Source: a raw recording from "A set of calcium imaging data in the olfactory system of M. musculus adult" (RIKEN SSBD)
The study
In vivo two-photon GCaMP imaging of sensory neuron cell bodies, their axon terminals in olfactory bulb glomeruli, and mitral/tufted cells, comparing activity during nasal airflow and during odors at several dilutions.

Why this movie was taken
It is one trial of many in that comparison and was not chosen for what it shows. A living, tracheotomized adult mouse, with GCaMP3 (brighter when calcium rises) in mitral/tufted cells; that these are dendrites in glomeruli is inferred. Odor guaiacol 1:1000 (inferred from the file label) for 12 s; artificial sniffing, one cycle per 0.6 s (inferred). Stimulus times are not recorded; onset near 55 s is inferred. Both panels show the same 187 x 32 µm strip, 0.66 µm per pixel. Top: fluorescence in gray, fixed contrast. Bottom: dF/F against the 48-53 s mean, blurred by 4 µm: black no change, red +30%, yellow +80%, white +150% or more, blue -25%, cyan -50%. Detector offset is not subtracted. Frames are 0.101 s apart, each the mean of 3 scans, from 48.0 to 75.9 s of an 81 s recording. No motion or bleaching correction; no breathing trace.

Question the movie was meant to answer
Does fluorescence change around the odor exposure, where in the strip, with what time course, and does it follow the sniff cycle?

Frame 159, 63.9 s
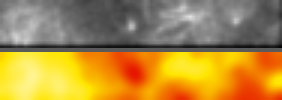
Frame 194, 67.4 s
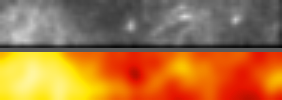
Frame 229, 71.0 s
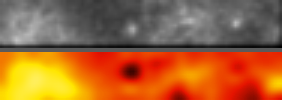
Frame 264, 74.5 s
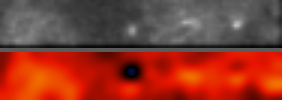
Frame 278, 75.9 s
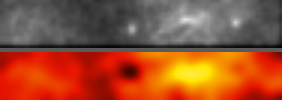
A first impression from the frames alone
Calcium rallies near the inferred end of the odor, and the slower group skips a trough. Seen: after several seconds of decline the slower group climbs again from 67.4 s. At 67.8 s it is near its brightest of this period while the core is in a trough, so the field did not simply brighten. Its average goes from about 90% to 110% and it misses the trough expected near 67.7 s. My notes place the rally 12.1-12.3 s after response onset in repeats. Known: some mitral and tufted cells respond to falling concentration (PMC6397952). Inference: this is an offset response, a release from adaptation or inhibition, or a flow change at valve closure. The skipped trough suggests one extra or early drive event rather than gradual disinhibition.

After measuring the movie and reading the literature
A second calcium surge when the smell stops
In all four trials of one mouse smelling guaiacol, a patch of the olfactory bulb that had been slowly fading lit up again about 12 seconds after its response began, probably because the odor was turned off, and its signal failed to drop for about one sniff.

What decides the cause is missing: no blank valve, no second exposure length, no valve trace and no imaging of sensory terminals. What follows is seen in one field of view of one odor, in 4 of 4 trials; odor removal as its trigger is inferred, and the mechanism is untested.

After seconds of fading, the slower left glomerular area brightens again. In the main movie its one-sniff mean goes from 1.41 to 1.85 in the gray panel and from 0.87 to 1.11 in the color panel, half-way at 67.55 s. At frame 198 it is bright while the faster core is in a trough. The skipped trough is the clearest part: the fall in sniff 20 is 0.00, 0.06, 0.03 and 0.02 in the four trials, the smallest of 26 sniffs in each, whereas all 24 falls in the six preceding sniffs are at least 0.30.

Response onset jitters by 0.8 s, and the rally follows it with a spread of 0.07 s, at 12.2 to 12.3 s. As the exposure is listed as 12 s, or 20 sniffs, the event falls in the first sniff that should lack fresh odor. I put an offset trigger at about 80%.

Movement does not account for it. The reference spot shifts by 0.7 to 0.9 px in two trials, but such shifts predict at most 0.03 to 0.08 against the observed 0.30 to 0.39. Three-scan averaging and blur act on all sniffs alike and cannot delete one trough; depth drift was not measured directly. The pump rhythm, read from the core, does not slip.

I had argued for a normal upstroke with a lost decline. The evidence is more mixed. The sniff-20 rise is above the median in 4 of 4 and the largest in 3 of 4; the fall in sniff 21 is also reduced; and troughs had deepened clearly more than peaks fell in only 2 of 4. Lost suppression (about 35%), sensory recovery from adaptation (30%) and extra or prolonged excitation (25%) remain open. The core does not rise in sniff 20 in any trial; its upstroke grows from sniff 21, clearly in 3 of 4. The edge spot rises slightly in two trials.

The kind of event is known: PMC8474650 reports 28 of 500 output measurements with both ON and OFF responses, and PMC13066794 suggests release from inhibition. PMC3578271 ran the duration test that is missing here. Only the sniff-by-sniff form may be new, and the probable source paper could not be read.

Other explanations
The first three are mechanisms; their chances overlap with the offset trigger.
1. Sensory-neuron recovery from strong adaptation or block as concentration falls, about 30%. For: the core's per-sniff rise also grows, clearly in 3 of 4; activity outlasts the event for seconds. Against: PMC8474650 saw complex dynamics in output, not input. Terminals not imaged here.
2. Extra or prolonged excitation (the first reader's preference), about 25%, raised from 15%. For: sniff-20 rise above median in 4 of 4, largest in 3 of 4. Against an early event: the upstroke begins on schedule; the largest departure is the missing fall.
3. Flow or pressure change at valve closure, about 10%. For: no blank trial. Against: the left group shows only 0.15-0.19 at 0.2-0.8 s after opening; core sniff phase is unchanged; core mean does not rise at sniff 20 in 4 of 4. Asymmetric flow at closing is not excluded.
4. Onset-timed event unrelated to offset, about 8%. Not separable with one exposure length.
5. Motion, focus, spill-over or display, under 2%. For: 0.7-0.9 px shifts in trials 28 and 29. Against: shifting the pre-event image by 2-3 px changes the left group by at most 0.03-0.08, and motion regression predicts -0.03 to +0.03, against 0.30-0.39 observed. Depth movement was not measured directly. The smaller gap rise may be spill from the left group.

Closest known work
Nearest: PMC8474650 (opened, passages). Mouse glomerular output by two-photon: 28 of 500 measurements had both ON and OFF responses and 2 of 500 had OFF only; complex dynamics were not seen in the input. Same: an excited output glomerulus rises again on odor removal. Left as new: only the sniff-by-sniff form at offset.
PMC13066794 (opened, passages): mitral/tufted glomeruli, 5 s odors, OFF patterns anticorrelated with ON; suggests release from odor-evoked inhibition. Differs: nearly exclusive ON and OFF groups.
PMC3578271 (opened, passages): juxtaglomerular OFF responses, 3% of responding cells and 2% of 91 responding glomerular regions; latency followed exposure length, the control missing here.
PMC6397952 (opened, passages): concentration-change cells; 46 of 49 change responses rose with increments and fell with decrements, so it supports the first reader's citation only weakly.
PMC8059884 (opened, passages): slow and prolonged glutamate input responses; no OFF rally in the passages read.
PMC7198493 (opened, passages): sensory-neuron silencing by overload; relevant to rival 1.

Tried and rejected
Field-wide brightening: core mean flat at sniff 20 in 4 of 4; edge spot flat in 2 of 4 and only 0.07 and 0.13 up in the others. In-plane motion: a check. Pump pause or slip: core phase unchanged. Fixed clock time: event follows onset. Saturation and duplicated frames: none relevant. Chance: pseudo-events at least 3 times smaller in each trial.

Processing of the raw data: the 3-scan mean gives about six samples per 0.6 s sniff and could blunt a trough, but it acts on every sniff, and 24 of 24 preceding falls survive it. Spatial blur can mix neighbors but the difference is strongest on the left texture. The excerpt (48-75.9 s) includes the whole event; the fixed baseline cannot create a transient. Undisclosed projection or depth drift cannot be excluded from the file alone.

Weak points: linear extrapolation overstates later residuals, including the core's small positive ones, so these are not evidence. No searches remained for terminal offset responses.

